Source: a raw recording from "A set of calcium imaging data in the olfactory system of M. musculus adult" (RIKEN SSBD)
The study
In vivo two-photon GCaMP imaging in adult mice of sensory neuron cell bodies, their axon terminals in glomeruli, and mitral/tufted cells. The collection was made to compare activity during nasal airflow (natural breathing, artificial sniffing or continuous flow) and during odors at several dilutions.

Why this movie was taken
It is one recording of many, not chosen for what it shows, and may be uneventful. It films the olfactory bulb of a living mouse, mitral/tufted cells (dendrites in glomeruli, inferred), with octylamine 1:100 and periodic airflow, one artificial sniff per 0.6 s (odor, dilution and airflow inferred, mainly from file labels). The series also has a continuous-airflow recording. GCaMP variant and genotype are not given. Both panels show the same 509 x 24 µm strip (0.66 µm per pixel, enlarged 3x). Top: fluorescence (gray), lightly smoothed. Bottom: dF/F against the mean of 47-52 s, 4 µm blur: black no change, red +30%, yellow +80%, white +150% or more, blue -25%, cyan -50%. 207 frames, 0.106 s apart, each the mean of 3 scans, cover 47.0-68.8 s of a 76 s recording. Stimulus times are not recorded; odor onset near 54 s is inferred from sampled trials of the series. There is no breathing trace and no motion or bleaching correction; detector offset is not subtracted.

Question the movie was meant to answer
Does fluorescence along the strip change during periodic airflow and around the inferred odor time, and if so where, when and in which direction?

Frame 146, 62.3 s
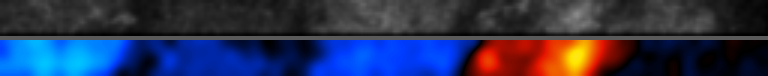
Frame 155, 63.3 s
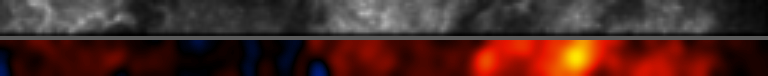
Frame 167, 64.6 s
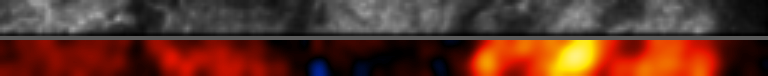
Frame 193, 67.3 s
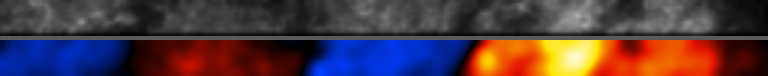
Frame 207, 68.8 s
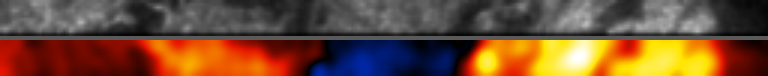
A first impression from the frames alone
Odor-tuned dendrites become active again after the odor response has ended, and the activity keeps growing for about 7 s. Frames: the inner core falls to about 25% above its mean near 61.4 s, then climbs to about 130-150%. The outer part goes from about its mean or slightly below to 80-85%, and the first responder from about 10-15% below to about 45%, still rising at 68.8 s. Slow calcium clearance cannot produce a renewed rise. Per the notes, a similar regrowth occurs in continuous-airflow companion recordings, so sniff pulses are not required. Inference: returning or desorbing odor, a receptor after-response, or slow excitation or disinhibition inside the bulb. The background does not explain it.

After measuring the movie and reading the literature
Smell-responsive dendrites switch back on after odor ends
In all four recordings of one strip of mouse olfactory bulb, dendrites that answered a smell go quiet when it ends and then slowly light up again for several seconds; in both recordings with rhythmic airflow, one group now pulses about a quarter of a second out of step with its original response, and leftover odor has not been ruled out as the cause.

What decides the cause could not be tested: there is no odor trace, blank trial, second odor or receptor-axon recording here, and all four trials appear to share one field of view. The regrowth is seen; why it happens is inferred.

When the octylamine response ends near 60.7 s (inferred), odor-responsive territories fall to a nadir and then climb. In the main movie the right-hand core goes from +0.42 to +2.25 dF/F, its outer part from -0.16 to +1.04 and the first responder from -0.25 to +0.53. Each rises in 10 of 11 successive sniff cycles, against 4 of 11 in an air-locked glomerulus between them, which stays near -0.16. Regrowth and the order core, outer, first responder recur in 4 of 4 trials. Growth of core and outer to the end of the clip is limited to the 2 of 2 periodic trials; in continuous flow both flatten. Sizes depend on panel: the blurred color panel gives about half. Averaging, drift and baseline choice cannot produce it.

Under sniff pulses the regrowth is sniff-locked; under continuous flow it is a smooth ramp, although the odor response there was pulsed. So the pulses follow the air stream; the slow drive beneath them could still be central.

The first reader missed that the pulses return with different timing. In regrowth the core is more than 90 degrees from the air-locked rhythm in 18 of 18 cycles (mean about 155 degrees, 0.26 s), having been aligned in 16 of 16 odor cycles. The outer part is beyond 90 degrees in 13 of 18. The first responder stays aligned in 18 of 18. Delay and advance cannot be distinguished.

I favor leftover octylamine re-exciting sensitive glomeruli as adaptation and suppression fade, about 55%. Amines can adsorb in olfactometers and be partly released later. Several measurements go against it. Odor should fall, not rise. The first responder answers odor at least as strongly as the outer part, yet returns later and lower in 4 of 4 trials. The odor and regrowth maps agree at 0.96 in periodic trials but only about 0.6 in continuous flow. The phase reversal needs an extra assumption. A neural after-response (about 25%) and rebound with inhalation-timed inhibition (about 13%) remain open.

Post-odor activity is a known kind: the nearest paper opened describes glutamate drive on mitral/tufted dendrites that returns slowly to baseline, and mitral off-responses are in print. A paper titled as an odor afterimage could not be opened, nor could the probable source paper (cited), which may plot these traces. What may be new is only the phase split, counted in two trials of one strip.

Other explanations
1. True after-response of receptor neurons or bulb circuit (about 25%). For: repeatable 4 of 4, odor-tuned, phase unlike the direct response. Against: sniff-locked in 2 of 2 periodic trials, so at least its pulses follow the air stream; a slow central drive made sniff-rhythmic by ordinary airflow input is not excluded.
2. Rebound or disinhibition, with antiphase made by inhibition at each inhalation (about 13%). For: left glomerulus falls to about -0.6; core minima coincide with air-locked peaks. Against: core keeps growing after the left glomerulus has recovered; first-responder pulses stay in phase in 18 of 18 cycles; the left glomerulus itself overshoots baseline in continuous flow.
3. Second stimulus or valve change after 61 s (about 6%). Stimulus times are not recorded. Against: gradual ramp, versus abrupt onset at 54.6 s.
4. Motion, focus, bleaching, saturation or display (about 1%). Against: flat middle glomerulus, sub-pixel drift, opposite phases in the same frames. Axial motion cannot be measured from one plane.
5. Slow calcium or indicator decay: excluded for the rise, since the signal passes through a nadir first.

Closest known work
Nearest opened: PMC8059884 (passages). Glutamate signals on mouse mitral/tufted dendrites, including prolonged increases that return slowly to baseline after odor. Same compartment and post-odor activity; no fall-then-regrowth or phase change in the passages read.
PMC4219419 (passages): occasional off-responses in mitral cells, none in almost 1000 tufted-odor pairs. Differs: no sniff phase in those passages.
PMC3578271 (passages): transient OFF responses in juxtaglomerular neurons.
PMC7378796 (passages): sniff-locking and odor-evoked phase shift of putative mitral cells; differs, during odor.
PMC5960692 (passages): on, off and prolonged responses in fly receptor axons and projection neurons.
PMC3715246 (passages): olfactometer adsorption and recovery of trimethylamine; no neurons.
PMC4585128 (passages): habituation recovery over minutes.
Not opened: PMC3761593 (Patterson et al. 2013, odor afterimage; not in the open collection), by title probably the closest; Matsumoto et al. 2009, persistent mitral discharge, seen only in a reference list.
Left as possibly new: the territory-specific sniff-phase split of the after-activity.

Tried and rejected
Repeated frames, saturation, lateral drift and global gain. Carry-over between trials: raw core baseline 13.2-15.3 in four files, no clear build-up, but trial order and interval are unknown. Phase shift as frequency-fit error: left and middle glomeruli hold phase in the same cycles. Phase shift as mixing of neighbors: uniform in 30-pixel bins over 540-600. Frame averaging: three scans give 0.106 s frames, about 5.7 per 0.6 s cycle, too fine to create a 150-degree shift and shared by all regions; it does limit timing precision. Processing: the gray and color panels give the same regrowth-phase counts. The dF/F baseline window (47-52 s) sets the zero but cannot create a rise after 61 s. The clip stops at 68.8 s of 76 s, so the end of the growth is not seen. Delay and advance cannot be told apart in a periodic signal. A registration attempt failed and was redone.

